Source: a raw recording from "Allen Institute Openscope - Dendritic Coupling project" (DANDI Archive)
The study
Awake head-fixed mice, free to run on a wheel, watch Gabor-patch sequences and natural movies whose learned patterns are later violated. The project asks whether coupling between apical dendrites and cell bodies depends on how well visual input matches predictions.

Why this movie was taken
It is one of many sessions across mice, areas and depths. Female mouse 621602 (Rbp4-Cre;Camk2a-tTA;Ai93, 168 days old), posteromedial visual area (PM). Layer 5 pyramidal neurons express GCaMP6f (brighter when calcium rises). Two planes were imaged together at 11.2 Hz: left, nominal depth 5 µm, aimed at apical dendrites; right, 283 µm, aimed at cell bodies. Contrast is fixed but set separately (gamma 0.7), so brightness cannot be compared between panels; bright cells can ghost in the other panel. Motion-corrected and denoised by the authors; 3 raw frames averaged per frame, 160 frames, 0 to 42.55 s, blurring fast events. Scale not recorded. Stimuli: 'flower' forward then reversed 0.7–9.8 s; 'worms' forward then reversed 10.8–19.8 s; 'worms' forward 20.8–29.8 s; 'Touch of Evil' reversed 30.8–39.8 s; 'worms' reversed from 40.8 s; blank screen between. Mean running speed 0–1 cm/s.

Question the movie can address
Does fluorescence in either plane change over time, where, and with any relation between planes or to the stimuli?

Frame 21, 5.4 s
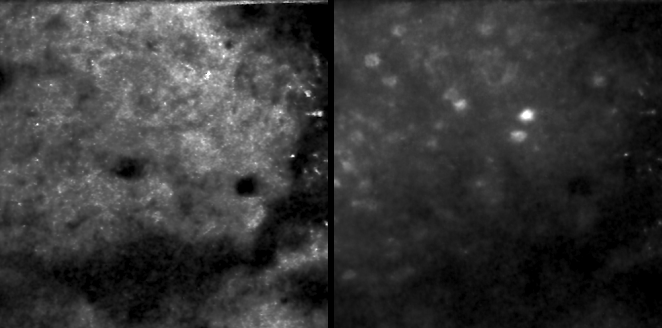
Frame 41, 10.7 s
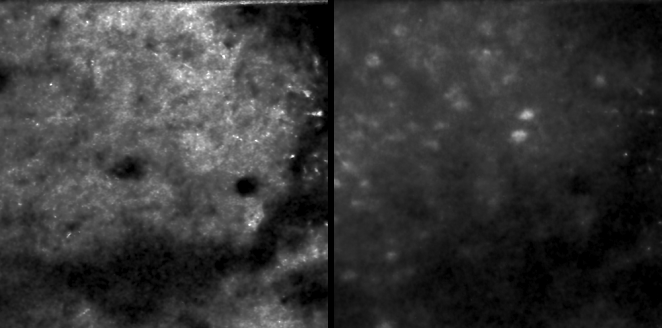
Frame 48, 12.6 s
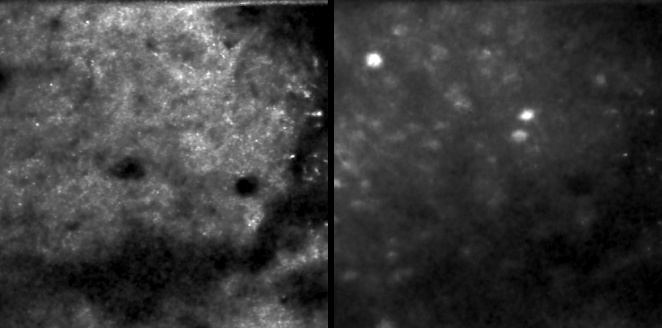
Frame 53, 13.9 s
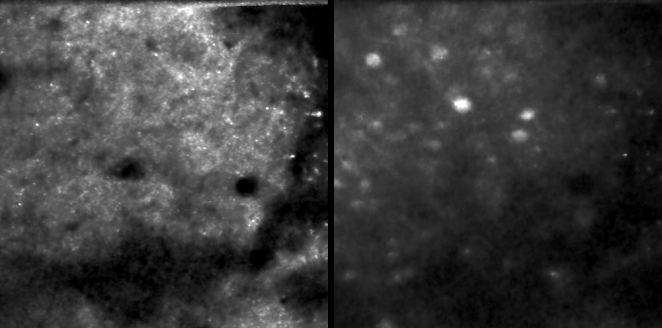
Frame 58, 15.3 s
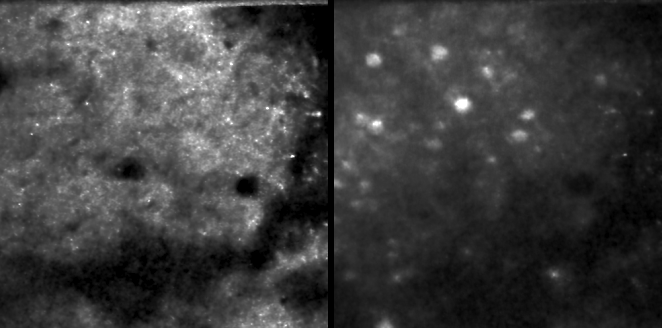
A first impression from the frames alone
The tuft cluster signals only the start of each somatic rise, while the soma stays bright for seconds. Seen: the cluster brightens at all five somatic rises (about 5.4, 11, 18, 28.5 and 33.2 s). It is gone or fading within about a second (by 6.2, 19.3, 29 and 33.7 s), while the soma then declines over several seconds. The earlier notes stressed this only near 19 s, but at least four events show it. Established: thin branches can clear calcium quickly, and apical dendrites respond preferentially to high-frequency bursts. Inference: each episode may open with a burst that invades the tuft and continue with slower spiking that stays near the soma, or tuft input may start an episode that the soma then sustains. Saturation and single-cell sampling limit this.

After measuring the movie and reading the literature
Tuft spot often fades before its cell body
In one mouse neuron, a spot near the brain surface lit up with all five activity rises of one deep cell body and faded sooner in four of the five, an ordinary difference already described between thin dendrites and cell bodies that does not show the spot marks only the start of each rise.

Mechanism comes first because it is untested: the deciding test, spike inference from unclipped 11.2 Hz traces, could not be run on this excerpt, and no trunk was traced.

What is seen: one layer 5 cell body rises five times after the clip starts, and a group of superficial processes about 45 pixels away brightens at 5 of 5. The rise exceeds all 94 time-shifted controls; the same site is chosen whichever event is left out, and none of 13 other somata matches. Ghosting and motion are poor explanations. The group is probably this neuron's apical tuft (inferred).

Its main blob falls to half sooner than the cell body in 4 of 5 events; at 11 s the two are equal. The difference survives noise simulation, removal of the long event, and site selection that favours slow signals. But it does not mark only the start. Display clipping at the soma's centre stretches the apparent plateau; in unclipped pixels the soma is half gone within a second at 4 of 5 events. At the one long event the blob stays above half-height for 2.1 s. Other parts of the cluster are inconsistent: the linear branch and one point miss the last event.

Faster clearance predicts much of the cluster, the first reader's own refutation test: R2 0.86 for the composite against 0.70 for a scaled soma, and 0.80 against 0.67 for the blob. It is not a full success. On held-out events the filter beats a scaled soma in 4 of 5 for the composite, 3 of 5 for the blob and only 2 of 5 at most for the linear branch, and it loses at the long event for all three. The constants are slow for GCaMP6f. The tuft is relatively weakest at the long event (0.34 against 0.52-0.72), which saturation or weaker invasion by low-rate spikes would both give.

In other movies 4 of 8 pairs, in 3 of 5 movies, show faster superficial decay; three are inconclusive and one opposite.

Could processing have made this? Averaging three frames blurs both planes alike but hides sub-0.27 s order. The authors' denoising might trim faint tails in small structures; this could not be tested. Clipping made the soma plateau look longer, and also clipped the blob, which works against the faster decay. Soma pixel choice changes the long event strongly (3.01 to 1.11 s). The excerpt limits the sample to five events.

The nearest paper opened, Francioni and colleagues, already states that layer 5 events are slower in soma than dendrites and that low-rate spikes attenuate towards the tuft; Kerlin and colleagues fit dendrites with their own decay. What is left is one more example.

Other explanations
1. Onset burst reaches the tuft and later low-rate spiking stays near the soma (about 18% as a real added contribution). FOR: blob/soma amplitude ratio is lowest at the long event (0.34 in one event against 0.52-0.72 in four), where blob clipping is least (8 px) and inferred late somatic drive is greatest (14-24% of total against 1-13%); low-rate spikes are reported to attenuate towards the tuft. AGAINST: late drive is small at three other events that still show faster tuft decay; the blob stays up 2-3 s at the long event; tuft saturation would also lower the ratio.
2. Tuft input starts the episode (under 5%). Blob peaks earlier once, later once, together three times; 0.27 s frames cannot order them.
3. Ghosting or motion (under 3%): offset site, at most 0.2 px shift.
4. A dendrite of another, coactive cell (about 5%): disfavoured by 5 of 5 events and by 13 other somata not matching, but unimaged cells remain possible.

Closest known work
Nearest: PMC6974354 (Francioni et al. 2019; opened, passages read). Awake mouse V1 L5 soma, trunk and tuft imaged semi-simultaneously. States that rise and decay of calcium events were slower in soma than in dendrites, cites buffering differences, estimates about 40% of somatic events lost by the distal tuft and attributes this to low-frequency backpropagation; 3% of transients branch-specific. Same: faster dendrite, coupling, burst idea. Differs: GCaMP6s, V1, identified cells. Left as new: only another example, in PM with GCaMP6f.
PMC6821494 (Kerlin et al. 2019; opened, passages): fits each dendritic segment as deconvolved soma or trunk activity convolved with its own exponential, because decay times differ between soma and dendrite. Closely related to the refutation test used here; motor cortex.
PMC13537764 (opened, passages): deconvolves L5 tuft and soma traces to mitigate kinetic differences; frontal cortex, GCaMP8m.
PMC10860604 (opened, passages): same programme, unpaired compartments.

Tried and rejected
Correlation with the raw soma trace alone: swamped by slow plane-wide changes. The soma's left-plane ghost as an unclipped readout: contaminated (correlation 0.70). Whole-trace kernel fits: drift pushed constants to limits and held-out fits were often poor or negative. Two earlier pair searches did not return the main pair, failing their positive control, and are not used; a check passed. In a check the held-out z scores with a slow-fluctuation null were modest (1.2-2.6), although the site was the same each time. Choosing sites by a late window alone gave a different or no usable site in 4 of 5, as expected if little late signal exists, but not evidence for it.

